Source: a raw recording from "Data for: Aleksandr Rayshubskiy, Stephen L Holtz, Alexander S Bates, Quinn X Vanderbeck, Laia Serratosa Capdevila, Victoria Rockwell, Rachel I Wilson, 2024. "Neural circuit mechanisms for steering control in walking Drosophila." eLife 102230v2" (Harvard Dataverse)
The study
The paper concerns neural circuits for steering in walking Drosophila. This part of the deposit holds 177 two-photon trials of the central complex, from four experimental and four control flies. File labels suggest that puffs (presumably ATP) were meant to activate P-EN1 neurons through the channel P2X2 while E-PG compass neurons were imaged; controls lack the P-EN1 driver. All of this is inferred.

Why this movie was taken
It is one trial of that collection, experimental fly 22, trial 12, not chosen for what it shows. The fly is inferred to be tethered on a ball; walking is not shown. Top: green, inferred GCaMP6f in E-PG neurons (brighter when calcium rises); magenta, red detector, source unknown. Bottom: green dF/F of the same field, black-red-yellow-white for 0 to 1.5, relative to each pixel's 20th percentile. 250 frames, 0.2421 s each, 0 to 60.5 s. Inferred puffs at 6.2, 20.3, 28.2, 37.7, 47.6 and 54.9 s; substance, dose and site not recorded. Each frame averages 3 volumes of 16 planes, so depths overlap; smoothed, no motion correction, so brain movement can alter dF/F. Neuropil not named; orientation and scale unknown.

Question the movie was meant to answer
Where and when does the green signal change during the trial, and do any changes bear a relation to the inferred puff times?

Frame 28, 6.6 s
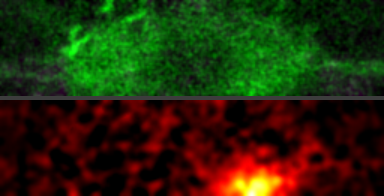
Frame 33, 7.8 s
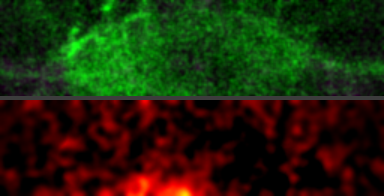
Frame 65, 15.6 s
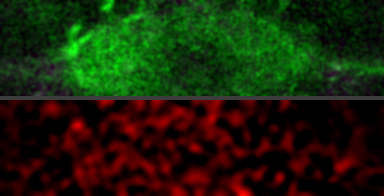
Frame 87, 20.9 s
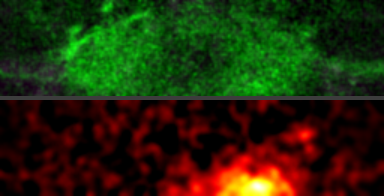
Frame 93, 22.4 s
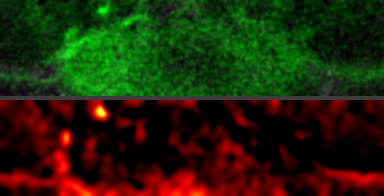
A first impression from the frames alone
All six inferred puffs bring strong E-PG activity in one sector, and two of them switch a bump over from elsewhere. Seen: dF/F in one sector reaches or nears the top of its range within about 0.5 s of every inferred puff. At the second puff an established bump on the other side is present at 20.4 s and replaced by 20.7 s; at the third a weaker bump is also replaced. The sixth starts from a nearly silent sector (55.2 to 55.4 s). Inference: P2X2-driven P-EN1 cells excite a fixed group of E-PG cells, and inhibition between wedges removes the rival bump. The same sector also flares without puffs, and the fifth rise begins before its inferred time, so no single event is decisive.

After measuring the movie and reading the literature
Puffs switch on one sector of fly compass
All six puffs in this recording made the same part of a fly's brain compass light up within about half a second, an effect the source paper already describes, while the claim that the puff also wipes out activity elsewhere did not stand out from ordinary wandering in this recording.

Two points speak against the full interpretation. In this trial, activity elsewhere did not fall more after puffs than at other moments with an equally bright rival (ratio 0.55 against 0.71, p = 0.20). And at the third puff the rival had already halved in the frame spanning the pulse, before the driven sector clearly rose.

The other half is solid. All six puffs were followed by a rise of 0.77-1.31 dF/F in one low sector of the E-PG arbor, first seen within about 0.35 s; the largest non-puff rise was 0.44. The raw green image rises too. Depth averaging, smoothing and 0.24 s frames can blur place and time but would not create increases tied to pulses. Images shifted little at five puffs; at the fifth a jerk and colour clipping spoil the amplitude, and bright activity on the upper flank preceded the pulse. The sector also flares without puffs, more weakly.

Across four driver flies, 21 of 21 tested puffs raised the fly's own fixed sector, 19 of 21 beyond every non-puff rise; the two exceptions are in fly 19. In one puffed control 0 of 7 did, although that fly had large spontaneous bumps. This is one trial per fly and one control, so the group claim rests on the paper.

Relocation is seen at puffs 2 and 3. Removal of the rival beyond matched moments appears in flies 19 (p = 0.03) and 23 (p = 0.005), not 22 or 17. Rivals fell below half at 15 of 21 experimental puffs but also 6 of 7 control puffs, so such drops are common without the driver. Inhibition between wedges is therefore untested here; lost excitation, a quick slide or a turn of the fly remain open, since walking is hidden and the ring is cropped.

The likely cause of the rise is ATP opening P2X2 on P-EN1 cells, which excite a fixed E-PG group; excitation of E-PG by P-EN is known from dissected brains. The nearest paper, opened, is the source itself: it reports bump jumps after ATP, rare jumps in controls, a tendency to jump to the same place in every trial, and hand-timing of puffs to maximise jumps. That timing partly explains why the bump began elsewhere. Green et al. 2019, cited for the method and effect, could not be opened.

Nothing new remains about the rise. A longer stay near the driven sector after puffs 4-6 occurs in this movie but not steadily in the other three.

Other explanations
1. Spontaneous bump motion or turning. For the sector rise: about 3%; 19 of 21 rises exceed all non-puff rises, but two in fly 19 do not and walking is not shown. For loss of the rival in this trial: about 40%; matched moments fall nearly as far (p = 0.20) and puff 3's rival begins to fall in the frame spanning the pulse.
2. Pressure, or ATP without P-EN1: about 3%. One puffed control shows no rise, and the paper reports jumps only rarely in controls. One control movie is thin evidence by itself.
3. Movement, averaging or display: about 1% for the rise. Raw green and small shifts argue against it; amplitude at puff 5 is uncertain.
4. Experimenter timing: the paper says puffs were hand-timed to maximise jumps. It explains why the bump so often sits elsewhere beforehand, not why the sector rises.
5. Rival lost by withdrawn excitation or a quick slide: not separable from inhibition. Activity spreads along the bottom edge in frame 86, the ring is cropped, and frames average 0.24 s.

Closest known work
PMC12279373 (opened): nearest; same experiment, same effect, same fixed landing site. Different only in pooling trials rather than discussing this one. Nothing about the sector rise or jump is left as new.
Green et al. 2019: cited there for procedure and bump jump; not read, guessed id PMC7688015 unavailable.
PMC5440168 (opened at matching passages): optogenetic P-EN activation evokes E-PG calcium rises; model includes recurrent inhibition. Same connection, but dissected brains and no moving bump.
PMC10881397 (opened at matching passages): ATP/P2X2 in the bridge on PFL2 cells; different target and readout.
Kim et al. 2017, ring attractor: seen only as a reference, not opened.

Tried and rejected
Motion, gamma and dF/F divisor as causes of the rise: rejected. Chance locking: rejected by circular shifts, leave-one-out blocks and comparison with non-puff rises. Puff-specific removal of the rival in this trial: tested against moments matched for rival level and not supported, p = 0.20. Caveat: at puff 5 the 'rival' block borders the driven sector and rises (ratio 1.77), which works against the test; it was kept because dropping it would be post hoc. The simple anticorrelation r = -0.51 and the brightest-block traces were set aside as evidence of inhibition, since wandering and regression to the mean produce both. Growth of response or residence with puff number: not repeated in other flies.

